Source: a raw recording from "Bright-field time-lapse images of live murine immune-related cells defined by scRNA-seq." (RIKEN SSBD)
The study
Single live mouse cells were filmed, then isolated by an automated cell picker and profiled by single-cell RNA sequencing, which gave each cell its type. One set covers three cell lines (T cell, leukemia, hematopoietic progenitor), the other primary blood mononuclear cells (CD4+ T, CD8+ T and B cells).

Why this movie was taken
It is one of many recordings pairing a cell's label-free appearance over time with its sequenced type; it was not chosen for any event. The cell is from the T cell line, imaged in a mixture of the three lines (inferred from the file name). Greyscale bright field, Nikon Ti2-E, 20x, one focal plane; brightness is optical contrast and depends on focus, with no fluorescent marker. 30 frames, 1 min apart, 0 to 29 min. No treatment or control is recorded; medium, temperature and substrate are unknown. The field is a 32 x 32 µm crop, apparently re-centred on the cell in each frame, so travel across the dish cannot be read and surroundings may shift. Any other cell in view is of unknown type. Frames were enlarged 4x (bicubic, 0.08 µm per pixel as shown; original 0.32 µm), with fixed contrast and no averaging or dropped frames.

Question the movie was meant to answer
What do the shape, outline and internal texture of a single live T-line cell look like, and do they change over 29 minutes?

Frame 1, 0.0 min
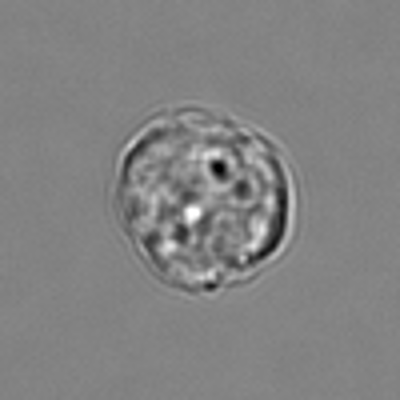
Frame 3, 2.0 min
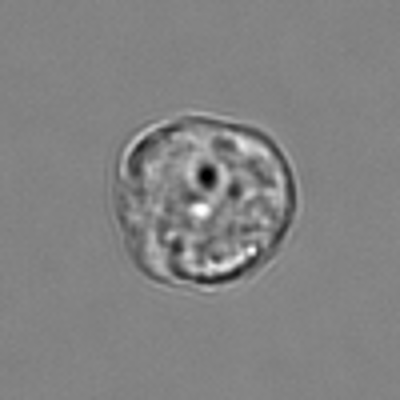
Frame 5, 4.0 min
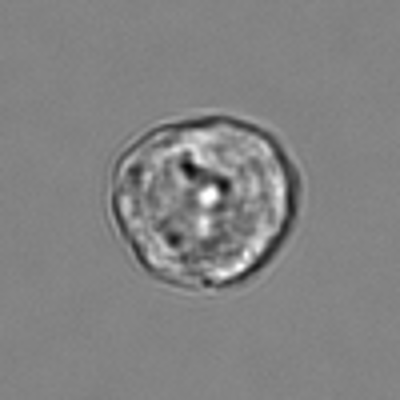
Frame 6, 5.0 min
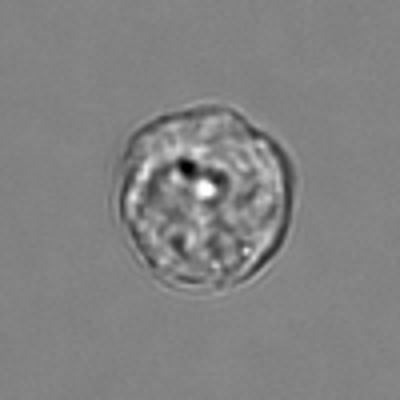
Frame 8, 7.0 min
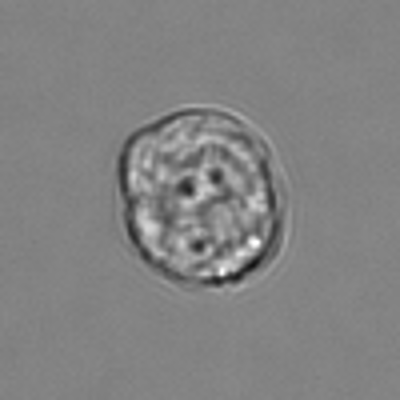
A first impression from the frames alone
The contents turn in one sense only, in two bouts separated by a pause. Seen: by eye, the axis of the dark pair turns about 85° from 0 to 14 min with only small reversals. It holds within roughly ±10° to 22 min, then turns a further 30° or so in the same sense by 26-29 min. Over the first bout, the line from the large body to the probable third body turns about 65°, and the granule cluster at the margin about 45° in the same sense by 10 min. Inference: random rocking should wander in both senses. A one-way turn with a pause suggests slow spinning of the cell (drift, shear or rolling on the dish) or a cortical or cytoplasmic swirl. Chiral actomyosin flow is known in some other cells and is only a guess here. The summary mentions turning but not that the late turn repeats the early sense. One cell cannot show a bias.

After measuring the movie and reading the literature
One cell's contents turn once, then stop
In one T-line cell the contents turned together by roughly 60 degrees in 14 minutes and then stopped; the supposed second turn was only a shift of one small body, and what drove the first turn cannot be told from one movie.

First, what could not be tested. Whether this turn is driven by fluid, heat or the cell itself needs uncropped fields, free debris, fixed cells or an inhibitor, and none is available. A shared handedness cannot be judged: one cell shows the turn, and only 2 of 5 other movies had a landmark that could be followed.

What is seen, in 1 of 1 cell. In the first 14 minutes the bodies inside this T-line cell and the granules near its margin turn the same way: the pair axis by 70°, longer lines by 48-54°, the granules about the centre by 39°. A rigid fit gives 58°. Registration of the texture, blind to the landmarks, agrees on the sense; it gives 60° in one setting and 79-123° in others. Swapped bodies or tilt alone are thus unlikely. After 14 minutes the change per minute drops from 8.7° to 2.7°. The early turn and pause are real.

The second bout is not a turn of the contents. The short pair turns a further 31°, but the longer lines turn 1-15° the other way, as do the rim granules by 6°, and the small body shifts about 1.3 µm against the others. Two bodies 2 µm apart are a poor compass for a 16 µm cell.

Is the early turn more than jostling? A sphere this size should turn thermally by 11-14° a minute and 41-53° in 14 minutes, with assumed viscosity and temperature. The measured 58° is reached by a random walk in 8-28% of runs, and the sign-flip probability is 0.13 when the window is free. Against this, texture steps were CCW in 12 of 13 accepted cases, and displacement grew faster than diffusion. Some drift is therefore plausible.

Does the whole cell turn, or only its inside? Rings of texture disagree: inner +73 to +77°, middle +24 to +38°, outer unreadable with 4 accepted steps. Only the granule cluster speaks for the rim. Whole-cell passive turning stays likeliest (65%); interior rotation is kept at 22%.

In both other trackable cells the sense reverses; the second T-line cell starts clockwise. This speaks against a fixed handedness but is hand-read and coarse.

Could processing produce it? The crop is re-centred, which hides travel but not rotation; enlargement by 4 adds no rotation. Projection through one focal plane can exaggerate short-axis angles, and probably did for the pair.

The nearest opened paper, on Caco-2 cells spread on a substrate (PMC12387757), shows one-way turning for over 8 hours. What is left here is one brief episode, without known cause.

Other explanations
1. Slow shear, rolling or convection as sole driver. For: one-sided texture steps and superlinear growth. Against: stops at 14 min with no recorded cause. The test (debris flow in uncropped fields) cannot be run. Included in the 65% above.

2. Nucleus or interior turning inside a stiller, deforming cortex. For: inner texture +73 to +77°, middle +24 to +38°, outer ring unreadable. Against: the rim granule cluster turns +39 to +48°, though it is one cluster and may itself lie inside the cortex. About 22%.

3. Handed (chiral) actomyosin flow. For: one sense for 14 min. Against: stops, slightly reverses; 2 of 2 other trackable cells reverse and the other T-line cell starts the opposite way. About 5%. A common handedness cannot be tested with so few cells.

4. Tilt or foreshortening alone. Against for the first bout: several long lines and the texture agree and L-T length stays 4.3-6.4 µm. Likely adds to the L-S excess and the late L-S turn. About 5%.

5. Swapped identities. Against: landmark-free texture agrees for the first bout. About 3% there; not fully excluded for S late.

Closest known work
PMC12387757 (opened at passages) is the nearest opened: singly isolated Caco-2 cells spread on a coated substrate show clockwise nuclear rotation with cytoplasmic circulation for over 8 h, in one sense, requiring actin and myosin II. Same: contents of one isolated cell turn together. Differs: adherent, spread, long-lasting, consistent across cells; here one round T-line cell turns CCW on screen (image handedness unverified) for 14 min and stops. What is left as new is one unreplicated episode in a T-line cell.

PMC10942803 and PMC6432717 (not opened; openings): chirality in patterned myoblasts and actin swirling in confined fibroblasts. Same: chiral behaviour. Differs: adherent, patterned.

PMC11536124 (not opened; opening): suspension cells rotated by droplet flow. Same: passive turning of a non-adherent cell. Differs: imposed fast flow.

Other searches showed no direct match. Thermal rotation of a sphere is established physics, not taken from an opened paper.

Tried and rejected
- Automatic blob detection alone mixed texture minima with the bodies; seeds were chosen by eye and refined. The summary in a check failed on an old numpy option and was redone in a check.
- Automatic tracking of the ring body in plate7_79 jumped to the cell edge in some frames; re-read by hand.
- Texture registration in the other four movies rarely beat its null; its sums were not used.
- The first version of this report said that the rim turning with the inside favours the whole cell turning as one body. Ring-by-ring registration did not support that: the outer ring was unreadable and the middle ring turned less than the inner. The claim was narrowed and the interior-rotation rival raised from 4% to 22%.
- That version also said only one other movie was trackable; a hand track in plate4_71 makes it two.

